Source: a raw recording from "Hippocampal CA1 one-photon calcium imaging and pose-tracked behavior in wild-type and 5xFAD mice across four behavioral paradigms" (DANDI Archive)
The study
A shared collection of miniscope recordings from dorsal hippocampal CA1 of freely moving mice in three open-field versions and a contextual fear task, for asking how cells represent place, movement, objects and context across days, genotypes and treatments.

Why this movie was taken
One recording of many, not chosen for its content. A wild-type male, 8 months old, explores a 44 x 44 cm arena with four fixed objects, day 2 of 4. GCaMP6s (AAV, CAG promoter) brightens as calcium rises in active neurons. Left: fluorescence. Right: local dF/F above each pixel's 30th percentile, diffuse background removed, black 0 to white +71.4%; field-wide changes show only on the left. 178 frames over 59.43 s, each averaging 10 raw frames (about 0.34 s), from 11 s into the session; rigid motion correction; 2.53 µm pixels; lossy compression. The animal is not shown. Scored behaviour: fastest (7-8 cm/s) at 2-6 and 54-56 s; mostly in a corner 5.3-37.0 s, largely slow; motionless 19.4-20.5 s; at objects 0.0-1.4, 2.3-3.3, 46.4-48.7 s; rearing 37.3-38.0, 47.6-48.1 s.

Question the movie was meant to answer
Which CA1 cells change in calcium, when and where, and does this relate to movement, location or objects?

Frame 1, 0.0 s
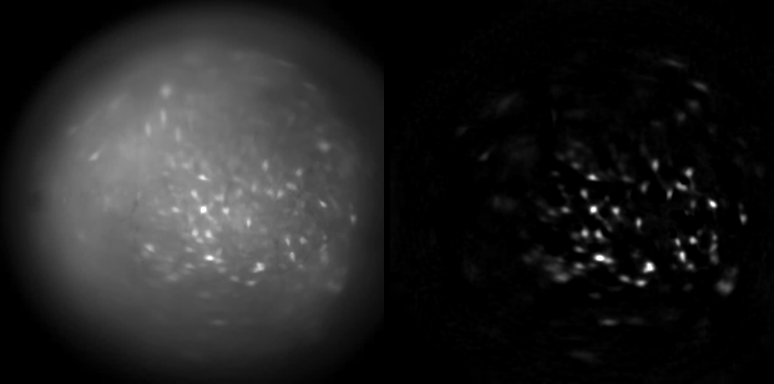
The system is a patch of dorsal CA1, where the somata of pyramidal neurons form a thin sheet viewed from above. CA3 and entorhinal inputs drive these neurons while local interneurons restrain them, so that normally only a sparse, changing subset fires at once. In other work many CA1 pyramidal cells fire at particular places, and some rates also vary with running speed or nearby objects. A burst of spikes opens voltage-gated calcium channels, and GCaMP6s reports the calcium. Its decay depends on expression: with viral delivery in cortex it halves in about 0.5 to 2 s, and stronger expression, which buffers more calcium, probably slows it [PMC4177405]. Each bright soma therefore reflects spiking now or over the preceding seconds. The CAG promoter is not specific to pyramidal cells, so some signals could come from interneurons or glia.

At this moment the mouse is scored at an object, and several dozen compact somata, concentrated in the better-focused half of the sheet, stand above their own baselines at very different strengths. Faint processes leave a few of them, probably proximal dendrites. Softer patches near the edge are probably deeper or overlapping cells, and the diffuse glow mixes neuropil with out-of-focus tissue. The population is therefore already active, but one frame cannot tie any cell to object, place or movement.

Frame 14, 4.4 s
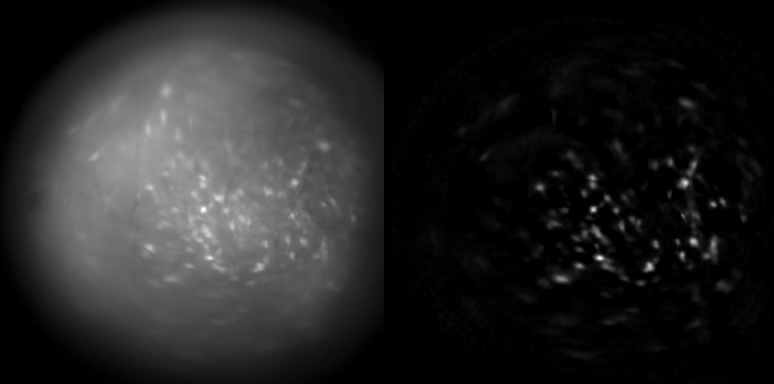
The active ensemble is turning over while the mouse leaves the first object, passes an object again and runs across the edge of the centre zone (3.3-4.1 s) toward the corner. Many somata that were strong at the start dim smoothly, and the brightest have lost only about a third of their signal after 4.4 s. Calcium signals therefore clear slowly in these cells, and a soma that is still bright need not have spiked again. Others join at different times: a central cluster builds from about 1.3 s, a soma on the far side of the sheet peaks near 2 s then declines, and another, rising from about 3 s, is strongest now. This staggered recruitment, without a sheet-wide surge, fits place cells being driven in turn along a path, but speed or the object could contribute, and one pass cannot separate them.

The latest soma now shows a thick process on one side and a thin, beaded one on the other. The beaded process brightens in step with the soma, as a dendrite of that cell would. The thick one appears about a second after the soma began to rise, so it may belong to an overlapping neighbour. Because pyramidal apical dendrites mostly run in depth, a long in-plane neurite suggests a basal dendrite or possibly an oriens interneuron.

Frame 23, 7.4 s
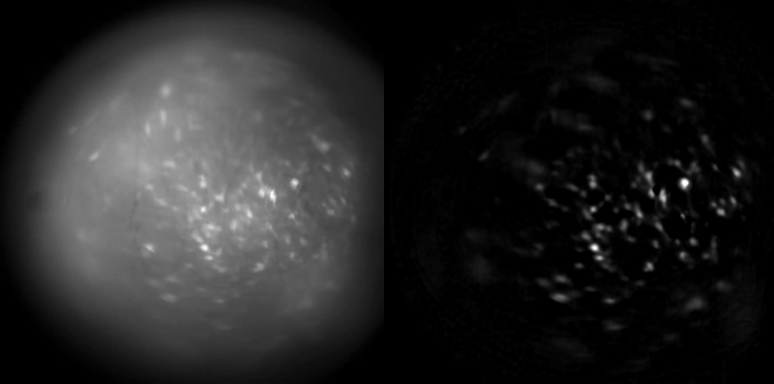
The active ensemble keeps turning over as the run ends and the mouse reaches the corner. The soma with the long neurites brightens further to about 6 s and is still bright at 7.4 s, while both neurites fade. Thin dendrites have a high surface-to-volume ratio and usually clear calcium faster than the soma, so this probably reflects faster dendritic clearance while somatic calcium persists, though some beads may be other cells.

Beside it, a pair of cells appears at about 5.4 s and strengthens to 7.4 s, and cells near the edge of the sheet join from about 6.4 s. In the central cluster, a patch flares at 6.0-6.4 s and then weakens, while an adjacent soma stays bright. Several cells active at 4.4 s have dimmed. The newcomers could be corner-related place cells, but slowing coincides with arrival; continued firing during the stay would favour location. The dark gaps around bright cells come from background removal and do not show inhibition.

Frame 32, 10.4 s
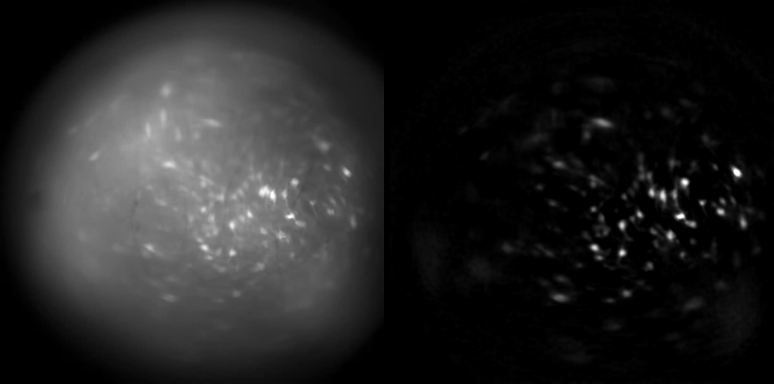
The active ensemble keeps changing although the mouse is now in the corner, so the turnover does not depend on a run across the arena. The soma with the long neurites dims slowly from 7.4 s, suggesting that its firing has waned while calcium clears. Just beyond it, a soma appears at about 8.1 s and a neighbour by 8.7 s; the first becomes one of the brightest by 9.4 s. A lower central soma builds between 8.7 and 9.4 s, and another rises only at 10.1-10.4 s.

Some arrival-time cells diverge: one near the edge of the sheet strengthens throughout, as a corner-related place cell might, while a nearby group peaks around 8-9 s and fades. Small shifts in position, heading or speed within the corner could drive this, as could internally generated sequences known from other work in CA1. Activity also spreads to a blurred, probably deeper cell in the sparser part of the sheet from 9.4 s, but these staggered onsets show no sheet-wide synchrony.

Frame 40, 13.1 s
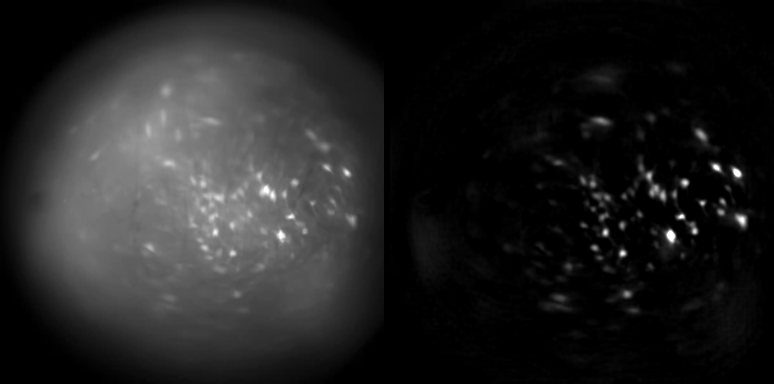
While the mouse stays in the corner, one CA1 cell completes a sustained climb and many others join across the sheet within about a second. A soma below the central cluster, rising since about 9-10 s, becomes one of the strongest by 12.1-13.1 s. GCaMP6s rises within a few hundred milliseconds of a burst, so a climb of 2-3 s implies repeated spiking that outpaces calcium clearance. The soft glow around it is probably scattered light, perhaps with some dendritic signal.

Three edge cells, two of them weak or absent at 11.8 s, are clearly brighter by 12.8 s, and a column of central cells, a soma nearby and lower-margin cells strengthen over the same second. About 15 of some 160 trackable cells are rising at once near 12 s, roughly twice the usual number. Such close onsets suggest shared input, perhaps from a new position or heading within the corner, or a cluster of sharp-wave ripples during slow behaviour; calcium at this speed cannot separate these. The edge cells' bright neighbour persists, as expected of a corner-related place cell or of slow clearance. Meanwhile several cells in the sparser half fade, so the ensemble shifts rather than rising as a whole.

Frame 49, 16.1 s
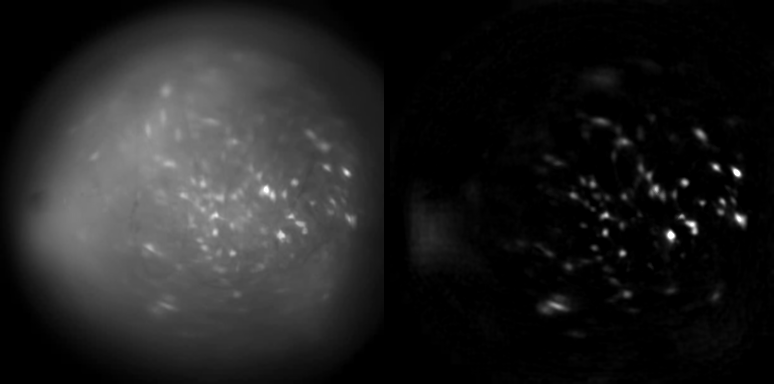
The active ensemble is now partly stable: a core of cells holds its calcium through the corner stay while a few others join one at a time. Several edge cells stay bright, and one is nearly unchanged since about 12 s, after a climb of some 6 s; it probably fired repeatedly. Its neighbours are already declining smoothly, so slow calcium clearance can explain their persistence. Corner-related firing is thus possible, but slow movement and slow decay remain equal explanations. The strong soma below the central cluster weakens slightly and its glow fades, suggesting that its firing has eased.

An elongated cell at the lower margin brightens between 13.4 and 15.1 s. A soft, arched cell appears on the opposite side by 14.8 s, and thin curved lines near it by 15.4-16.1 s may be its dendrites. Beside the strong soma, a new cell emerges at 15.4 s and is bright by 16.1 s.

A broad, cell-free calcium signal also builds from about 11 s at the far edge of the sparser half. By 16.1 s it spans roughly 120 µm and creeps along the edge at several micrometres per second. Focus or blood flow would not easily move a compact patch this way. It resembles the slow calcium microwaves that follow strong viral indicator expression in CA1 [PMC11265795]; glia are another candidate.

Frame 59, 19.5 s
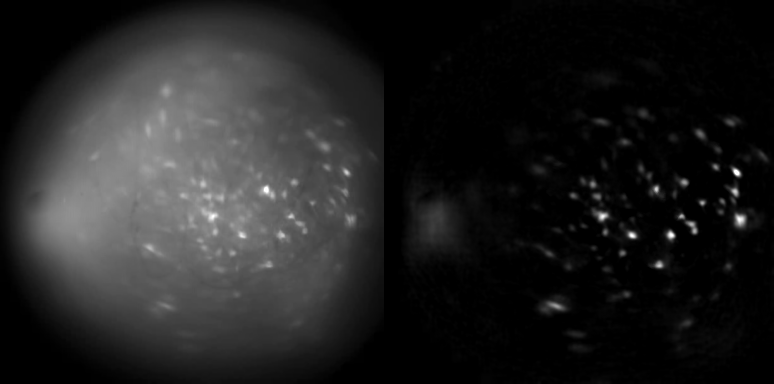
A few CA1 cells join almost together just before the mouse stops, while the corner ensemble persists around them. Between 17.1 and 17.8 s a soma near the strong one goes from weak or silent to bright, another appears below them, and an edge cell brightens between two persistent neighbours. By 18.5 s all three are stronger and a soma in the central cluster has flared. Only about six cells across the sheet are rising at once here, no more than usual, so their timing may be coincidence; shared excitation from a small change in posture or heading, or a ripple, is possible but not needed. The onsets precede the scored motionless period (from 19.4 s) by over a second, so full immobility did not trigger them, though slowing might have.

By 19.5 s most newcomers have only begun to dim, as slow clearance allows without much further firing. The strong soma and the pair beside it wane, and the curved, dendrite-like lines fade. One edge cell instead brightens and broadens, probably from renewed spiking or an overlapping neighbour.

The broad signal at the far edge strengthens further, reaching about 150 µm across, and its centre advances along the edge at roughly 10 µm/s. This is a travelling event separate from the individual somata.

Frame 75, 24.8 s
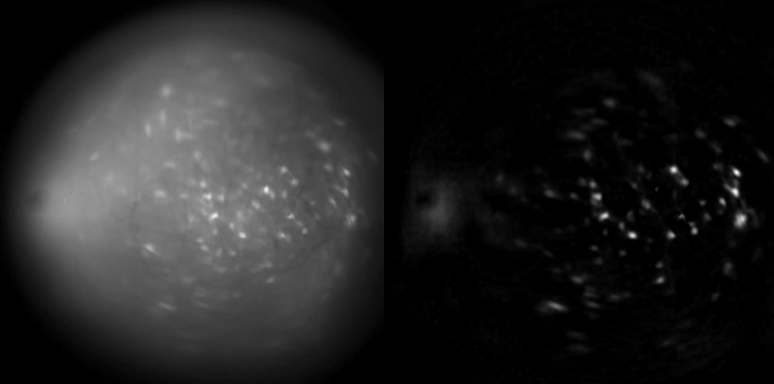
CA1 recruits relatively few new cells while the mouse is motionless, and activity then passes to others as the corner stay continues. Between 19.5 and 20.5 s, several somata near the bright central cell, an elongated cell beside the central cluster and a cell nearer the edge rise, but across the sheet only about two to five cells are rising at any moment, fewer than usual. The motionless second is therefore no population burst; a ripple could recruit a few cells, but neither the timing nor the imaging shows one. Most of these cells then weaken over seconds as their calcium clears.

Later onsets are staggered. A soma at the lower margin of the active group appears by 22.2 s, while a short column in the central cluster strengthens to about 23.2 s. By 24.8 s another soma flares beside a previously active neighbour, and an edge cell brightens sharply with a thin line beside it, probably a dendrite. Of the older edge cells, one declines steadily and another rises again in small steps, so only the second clearly keeps firing beyond the motionless second.

The travelling signal at the far edge peaks at about 20-23 s, some 150-160 µm across and about two thirds above its own baseline, and keeps moving along the edge.

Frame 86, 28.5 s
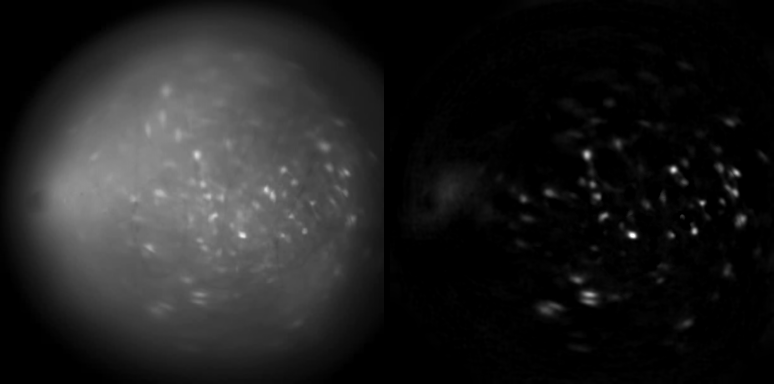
While the mouse stays in the corner, CA1 activity passes to new cells and the long-lasting edge cells fade. The broad edge cell holds to about 26.2 s, then dims, and its neighbour continues a smooth decline already under way. With the mouse still in the corner, presence there alone does not fix these cells' rates; a shift in exact position, heading or alertness, or firing-rate adaptation, could ease their firing.

The soma below the central cluster strengthens between 25.2 and 26.2 s and remains the brightest cell to 28.5 s, declining only about a tenth; one strong burst followed by slow clearance explains most of this. Two parallel, elongated cells at the lower margin rise together between 26.2 and 27.5 s and stay bright, suggesting shared input, although overlapping light could couple their signals. A soma above the central column then jumps by 27.9 s, with a thin process running toward the column, probably a dendrite. These separate, staggered onsets resemble sequential recruitment more than one population burst.

The travelling signal at the far edge loses over a third of its strength by 28.2 s and starts to turn inward into the sparser half of the sheet.

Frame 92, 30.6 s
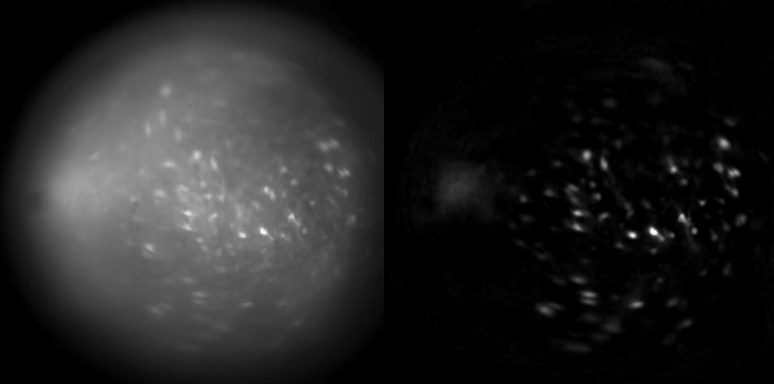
Several CA1 cells are recruited across the sheet within about a second as the mouse briefly leaves the corner zone (29.7-30.3 s) and returns. A soma beside the long-bright one appears at 29.5 s and becomes the strongest cell by 30.6 s. An elongated cell at the lower margin joins early, and from 29.9 s several cells beside the central column and one near the edge follow. Meanwhile the previously dominant soma and the paired elongated cells dim slowly, so this is selective recruitment. At its height about eleven cells are rising together, a modest excess over the usual eight.

The later onsets coincide with the short excursion, so a new position, heading or movement is the most direct explanation; the first cells rise slightly before the scored crossing and could reflect preparation to move. These onsets also span longer than one typical ripple (about 0.1 s), which makes a single ripple unlikely.

Another soma brightens together with branching processes, as expected if bursts drive calcium entry into its dendrites. A long process by the central column glows faintly before the elongated soma at its end is bright, perhaps from dendritic input, though it could belong to another cell.

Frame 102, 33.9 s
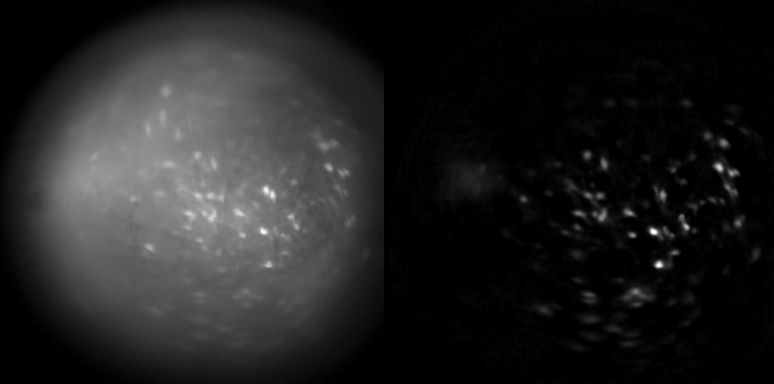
The selective recruitment gives way to a staggered sequence in which individual CA1 cells take over with the mouse back in its corner. The strongest soma keeps its brightness with only a slow decline, by slow clearance or some continued spiking, while many of its co-recruited neighbours dim. Just below it, a soma barely visible at 31.6 s becomes one of the brightest by 32.9 s and stays so, a fast onset that suggests a strong burst or train of spikes. Another cell above the strongest soma follows at 32.9 s, then several left-central cells brighten together between 33.2 and 33.9 s, suggesting shared input.

One edge cell, first strong near 13 s, brightens again in two steps by 33.2 s, while the two longest-lasting edge cells stay weak. The edge ensemble of the early stay is therefore not reinstated; single members return independently. Such bouts fit place firing modulated by exact position, heading or alertness, though no scored behaviour identifies the cause.

The long process beside the central column fades by 32.9 s while the soma at its end remains visible, consistent with faster dendritic clearance if the two belong together. The travelling signal moves inward through the sparser half and fades.

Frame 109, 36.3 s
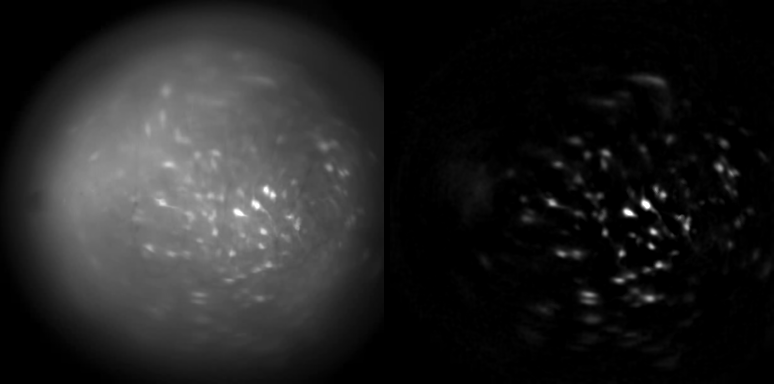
CA1 activity passes to a new group of cells in the last seconds of the corner stay, in the largest wave of recruitment so far: between 34.9 and 35.6 s up to about 18 of some 160 trackable cells rise together, twice the usual number. A soma beside the previously strongest one climbs from 33.5 s and is among the brightest by 34.9 s. Its neighbour is then only faint, but is very bright by 35.6-35.9 s and has a long, thin process. Such fast brightening of soma and neurite suggests a burst whose back-propagating spikes admit calcium into a dendrite.

A row of lower somata joins by 35.6 s, a cell on the sparser side also shows a long process by 36.3 s, and soft, arched signals appear at the far margin, probably from deeper cells or dendrites. The earlier leaders and edge cells weaken, so the ensemble is replaced rather than uniformly excited. This precedes corner departure (37.0 s) and rearing (37.3 s), so a turn, altered posture or rising alertness could contribute, as could internally generated bursts.

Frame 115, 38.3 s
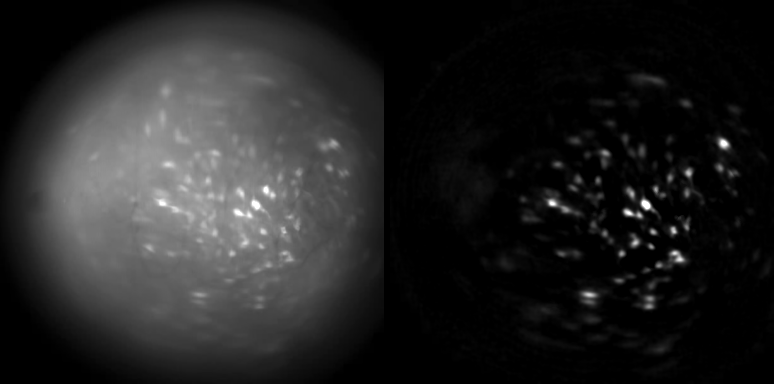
CA1 recruits more cells at once than at any earlier time as the mouse leaves the corner (37.0 s), enters the centre zone (37.2-38.0 s) and rears (37.3-38.0 s), while much of the preceding ensemble persists. About 20 of some 160 trackable cells are rising near 38 s, and the diffuse glow, largely neuropil and unfocused tissue, starts to recover after lying about a tenth lower through the slow middle of the corner stay. A small cluster beyond the lower row of somata starts to brighten by 36.9 s and strengthens to 38.3 s. From 37.3 s an edge cell rises steeply and becomes one of the brightest; it and a far-side cell had also joined during the brief exit from the corner zone near 30 s, a match two cells could show by chance. Near the edge, another soma rises from 37.6 s, followed by a thin, curved process, probably its dendrite.

Departure, centre entry and rearing are too close together to separate. New location, changed posture, movement or heightened alertness could each drive this recruitment, and one rear cannot identify rearing-related cells.

The strongest soma stays bright while its long process fades, again suggesting faster dendritic clearance, perhaps with continued but less intense somatic firing.

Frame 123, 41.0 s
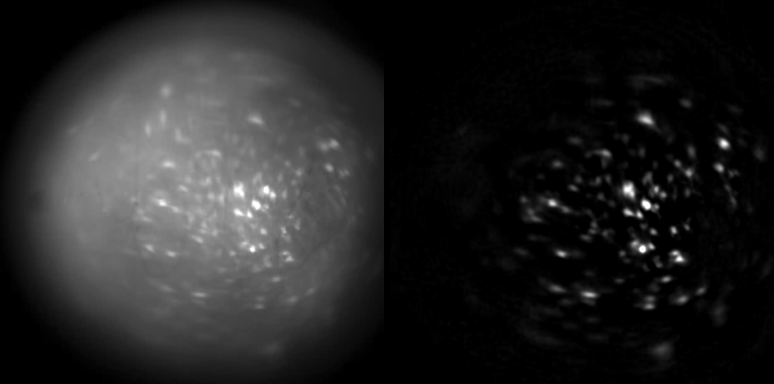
After the rear ends, CA1 activity passes to new cells in staggered order, while the brightest cells from the departure stay on or decay slowly. The soma beside the strongest one brightens steadily from 38.6 to 39.6 s and stays bright to 41.0 s, so it probably spikes repeatedly. Below it, a cell emerges at 39.3 s beside an already active neighbour and becomes one of the brightest by 40.6 s as that neighbour dims. A soft, probably deeper cell on the sparser side climbs from 39.3 to 41.0 s, and elongated cells at the lower margin join from 39.3 s.

These onsets outlast the scored rear by one to three seconds, so rearing itself cannot be driving them directly. A changing position outside the corner is a good candidate, but direction and speed also change and no return pass has tested it. The edge cell that jumped at 37.3 s dims only gradually, as GCaMP6s decay with some residual firing would allow, and the lower row of somata largely fades.

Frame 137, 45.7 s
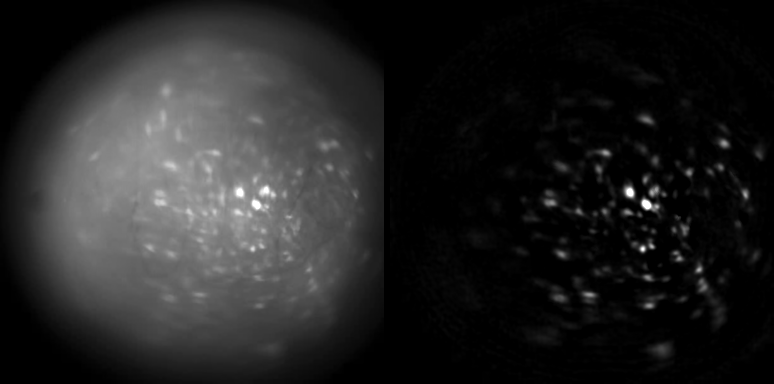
Two central CA1 cells dominate while two dozen others stay moderately active and a few take turns toward the margin, as the mouse crosses the centre zone (41.4-43.8 s) and returns to the wall before its next scored object visit (46.4 s). One central soma, lit since about 35.6 s, holds its brightness. Its upper neighbour becomes a compact, very bright soma by 43.3-44.0 s as the softer signal beside it fades, and keeps brightening to 45.7 s. Fluorescence in this tissue typically halves in about 5 s once firing stops, so a level held for ten seconds in the first cell, and a rise in the second, require repeated spiking; clipping at the top of the scale could hide changes in rate.

Below and to the side, a soma appears by 42.6 s, peaks near 43.3 s and dims, while signals just beyond it emerge by 45.0 s and lengthen into a faint trail. These may be separate cells or dendrites, and the delay of over a second is too slow for a back-propagating spike. A cell near the edge also strengthens from 43.3 s, and a small cluster joins at 45.0 s.

The lower bright soma and several edge cells meanwhile wane. Changing position could drive these handovers, but an approach to the object or altered speed remains possible.

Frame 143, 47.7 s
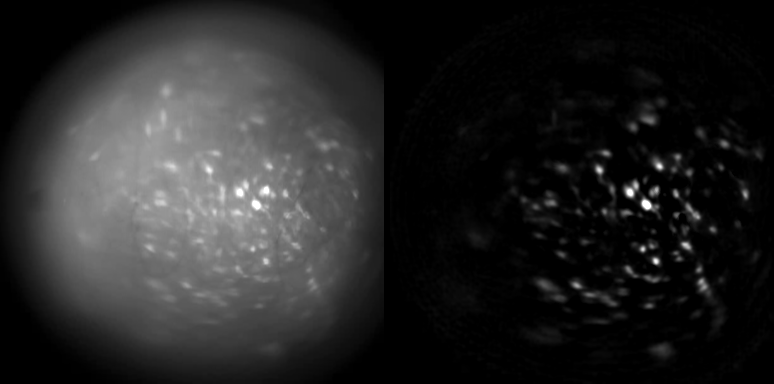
CA1 recruits further cells in staggered order as the mouse reaches an object (46.4 s) and begins to rear (47.6 s), while the two dominant central cells persist. A soma above that pair emerges at 46.0 s and is very bright by 46.7 s. Because its rise starts before scored contact, approach or location could drive it as well as the object. A second soma strengthens through 46.3 s, and a winding process running from it becomes clearer by 46.7-47.0 s, probably a dendrite admitting calcium during bursts.

A later group builds from about 47.0 s: a soma beside one of the dominant cells, another below them, one farther toward the edge, and an oblique neurite-like streak that is faint at first. These onsets precede the scored rear by about half a second, so rearing did not start them, though preparing to rear or investigating the object might have.

The mouse had visited this same object briefly at 2.3-3.3 s. Nearly all the cells that rise now did not rise then, which argues against a strong, repeatable object response. The two visits differ in length, speed and posture, however, so they cannot exclude object cells.

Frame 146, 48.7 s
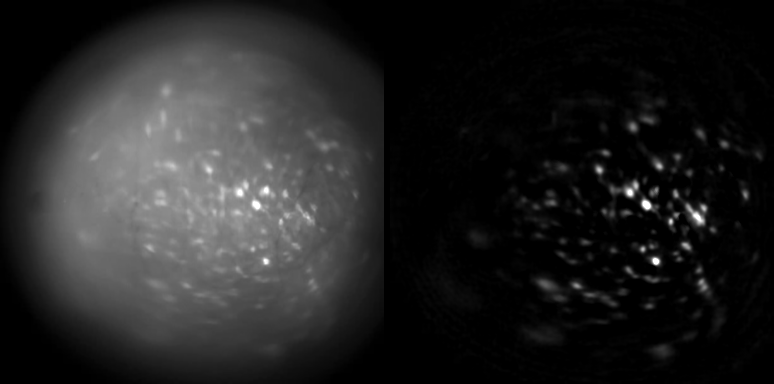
The active ensemble reaches its largest size of this object visit at about 48.0 s, then begins to shrink to fewer, stronger cells as the mouse ends its rear (48.1 s) and the visit draws to a close (48.7 s). The soma in the lower group, already active at 47.7 s, intensifies by 48.3 s and stays very bright, so it probably fired a strong burst or train. The oblique streak toward the edge brightens in every frame, most at one end, which suggests a soma with an in-plane dendrite filling with calcium through repeated spiking, though overlapping cells could look the same. A small cell between it and the dominant pair joins by 48.3 s.

Both dominant cells stay bright through the rear, but it lasts only half a second, far shorter than their calcium decay, so this says little about posture. A short bridge beside the upper one appears by 48.0 s, possibly a dendrite or a neighbouring cell. The soma that rose before contact has been weakening since about 47 s while the mouse is still scored at the object, so object proximity alone does not sustain its firing; exact position, heading or adaptation may matter.

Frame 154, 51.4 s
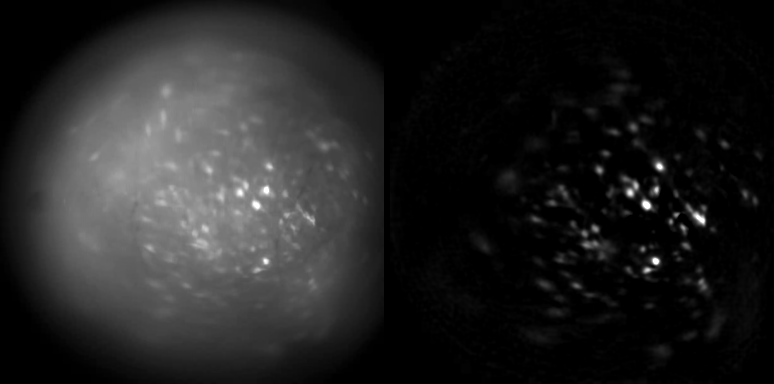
CA1 recruits a local group of cells after the object visit ends (48.7 s), while three strong cells remain bright. On the sparser side of the dominant pair, one soma emerges by 49.7-50.0 s. Several neighbours then brighten together between 50.4 and 51.0 s, and a soft glow grows among them. Such close onsets suggest shared input, and the glow is probably neuropil or deeper cells. The soma above the pair that first fired before object contact was still dimming to 50.7 s, then jumps and is very bright by 51.4 s. It fires again with the mouse away from the object, which weakens any reading of it as an object cell.

The lower dominant cell holds a steady level 2.7 s after the visit, so its firing does not require ongoing object contact. The lower-group soma and the end of the oblique streak are also bright but already declining, as slow calcium clearance after the visit predicts, so they need not have kept spiking. The upper dominant cell weakens, and the rest of the streak thins, fitting faster dendritic clearance. No scored behaviour marks the new onsets, which precede the fast run (54 s); changing position or heading remains a candidate.

